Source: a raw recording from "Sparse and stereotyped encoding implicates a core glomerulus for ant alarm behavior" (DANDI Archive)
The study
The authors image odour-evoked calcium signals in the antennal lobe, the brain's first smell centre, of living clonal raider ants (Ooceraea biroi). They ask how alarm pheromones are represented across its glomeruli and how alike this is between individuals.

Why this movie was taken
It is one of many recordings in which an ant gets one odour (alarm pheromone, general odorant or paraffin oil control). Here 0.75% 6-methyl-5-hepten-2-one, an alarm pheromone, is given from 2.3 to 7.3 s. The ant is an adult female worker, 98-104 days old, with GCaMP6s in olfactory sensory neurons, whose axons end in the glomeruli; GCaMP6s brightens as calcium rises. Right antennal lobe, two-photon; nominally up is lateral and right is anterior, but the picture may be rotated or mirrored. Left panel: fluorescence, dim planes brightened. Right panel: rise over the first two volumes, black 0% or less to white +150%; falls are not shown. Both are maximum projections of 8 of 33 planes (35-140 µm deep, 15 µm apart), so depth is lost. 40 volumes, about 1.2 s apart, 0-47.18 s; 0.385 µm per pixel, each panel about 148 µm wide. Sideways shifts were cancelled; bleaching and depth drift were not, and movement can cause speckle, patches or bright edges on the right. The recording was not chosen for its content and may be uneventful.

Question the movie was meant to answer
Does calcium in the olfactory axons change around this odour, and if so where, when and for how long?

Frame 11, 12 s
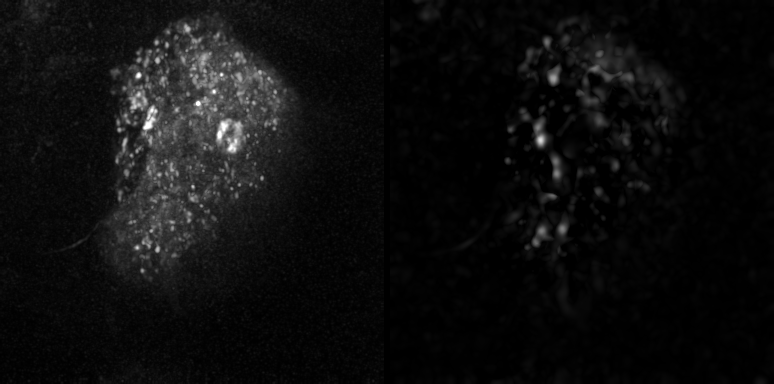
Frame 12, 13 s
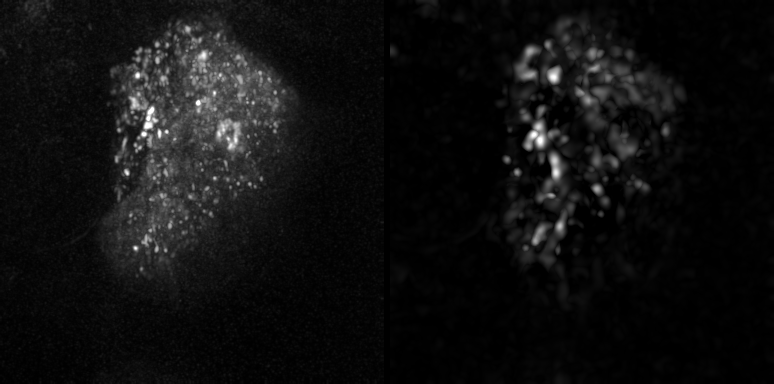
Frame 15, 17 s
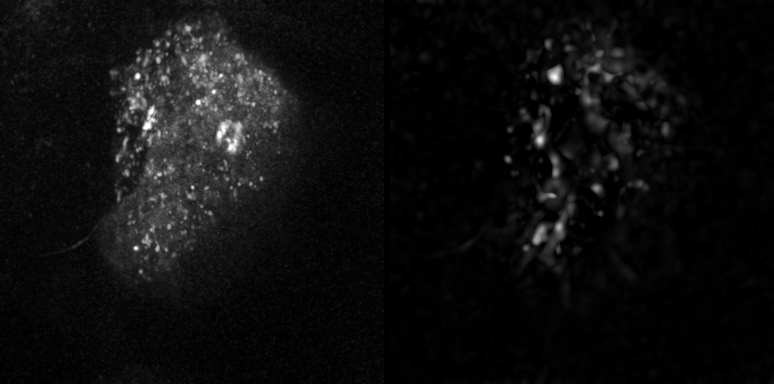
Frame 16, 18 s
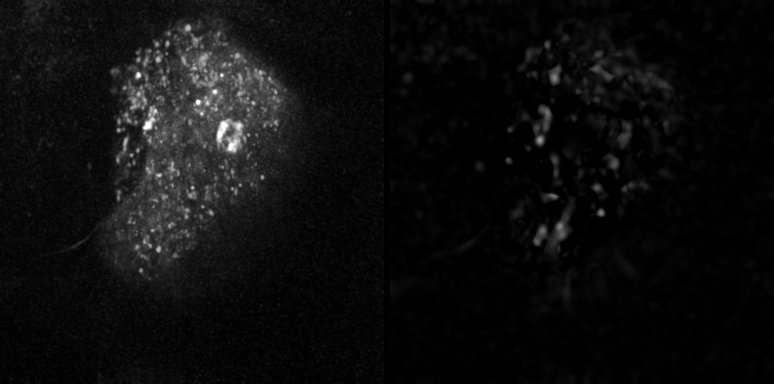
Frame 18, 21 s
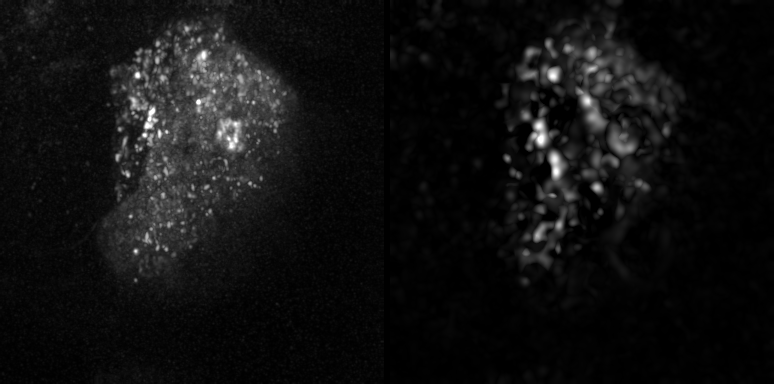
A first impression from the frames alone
One glomerulus stays brighter than rest for over 30 s, starting only after the pheromone pulse. Frames: the ring-like profile is no brighter than rest at 4 and 7 s, outshines its surroundings from about 12 s, is strongest near 24 s, and is still brighter at 41-44 s, when its section resembles the first volumes. It neither follows nor opposes the flank flashes. Inference: calcium is raised late in the terminals of one receptor type. An onset about 4 s after a 5 s pulse is unusual for a direct receptor response. Slow odour delivery, lingering odour, spontaneous firing or a residual depth offset could explain it.

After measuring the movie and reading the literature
Late, lasting glow in one ant smell unit
In one recording, after a 5 s puff of alarm scent, one unit of the ant's first smell centre brightened from about 11-12 s and stayed brighter than its surroundings to the end at 47 s, probably an ordinary slow scent response, but a blank-scent control and full depth data are missing.

What could not be tested comes first. No paraffin oil trial was available, only 8 of 33 planes are shown and projected, and nobody measured when the odour reached the antenna. The best available repeat, the same odour in the same ant, is weak.

The antennal lobe is where smell-neuron axons gather into glomeruli. In this movie one bright, hollow profile brightens after a 5 s alarm-odour pulse. Relative to its surround it is flat until about 8.5 s, climbs at 11-12 s, peaks near 24 s at 42% above its early level, and is still 20% up at 47 s. Its own brightness rises while the lobe dims, so bleaching alone cannot explain it.

Could the projection have produced it? In part, yes. The tissue jumps in depth between volumes, and the dF/F panel flashes with it. I therefore compared only early and late frames showing the same section of surrounding tissue. The rise was 30% at all three levels of strictness, above 159 of 159 control discs and 20 of 20 bright spots. No control is as large and bright as the ring, so some depth error remains possible.

Repeats are mixed. A similarly placed profile rises in three of five other movies, all from other ants, by 44, 39 and 17%. In one of these the region was chosen after seeing the response, and a centre picked from early brightness alone confirms only one of the three. In the same ant, neither of two movies clearly repeats it: same odour, 13-15.5%, equalled by some controls; 4-methyl-3-heptanol, a fall of 18-22%. That fall may be suppression, bleaching or drift.

The claim that a late onset is unusual fails. The same laboratory's follow-up, the nearest paper I opened, uses frames 1-5 as baseline, frames 9-14 as peak and sums to frame 40. Fly receptor neurons also show responses that outlast the odour, with shorter documented persistence.

Seen: one profile, late and lasting, in this movie. Not shown: that the odour caused it, that it is one receptor type, or why it lasts. I give 55% to an ordinary slow odour response, perhaps of the known glomerulus PG_b (a guess from position and shape), 25% to residual depth error, 15% to spontaneous change. The source paper could not be opened. The only possibly new part, persistence to 47 s at this low dose, is not established as new.

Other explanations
1. Residual depth drift through a bright hollow glomerulus, about 25%. For: section similarity to baseline falls from 0.95 to 0.52-0.8 and the profile changes shape; 15 um plane gaps; -20% in another movie of the same ant after the same matching. Against: +30% unchanged at stricter matching; the late ratio hardly depends on section similarity to baseline (r = 0.13). No control spot is as bright and as large as the ring, so a ring-specific depth error is not excluded.
2. Spontaneous or tonic change not caused by the odour, about 15%. For: 0 of 2 clear repeats in this ant, no paraffin oil trial. Against: rises in 3 of 3 other ants, all given alarm odours.
3. Slow delivery or lingering odour: a sub-case of the best explanation; inseparable from slow receptor kinetics without a concentration trace. In flies odour pulses differ physically between substances, yet fast pulses can give slow responses.
4. Bleaching, display scaling or saturation alone, under 5%: absolute ring brightness rises while the lobe falls; saturation would hide, not create, a rise (inference).

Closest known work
Nearest: PMC11265976 (opened), Pheromone representation in the ant antennal lobe changes with age. Same: species, indicator, lobe, method; few alarm-responsive glomeruli including PG_b and PG_a; late peak window and summation to frame 40; 3-hexanone responses in PG_b declined more slowly in old ants. Differs: ages, 48% dose, other alarm odours. Left as new: at most, persistence to 47 s at a 0.75% dose of this odour, in text I could read; it may be in the unopened source paper.
PMC5960692 (opened): fly receptor axons show on, off and prolonged responses (medians 25, 44, 27%); in most glomeruli positive responses return to baseline within 20 s.
PMC5696509 (opened): fly receptor neurons show slow responses to 1 s pulses, generally incomplete return in 15 s.
PMC13733831 (opened, abstract only): spontaneous activity in developing pupae, not adults.
PMC9941220 (opened): alarm behaviour; no match for this odour name.

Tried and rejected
Right panel alone: also rises when the whole lobe flashes with movement, and it shows the largest rise among planes, so it is biased upward (movie caption). Matching sections across movies of the same ant: best matches only 0.45-0.72, too poor for a depth baseline. Late onset as anomaly: rejected. Bleaching or scaling alone: rejected. Early-brightness centre picking: agrees in main, other2 and other4, picks other spots in other3 and other5. The other5 centre was moved to the profile that rises, so that positive was chosen after seeing the data. Other2 matches are weak (NCC at least 0.58) and its SD for bright controls could not be computed because some control spots gave no valid value.

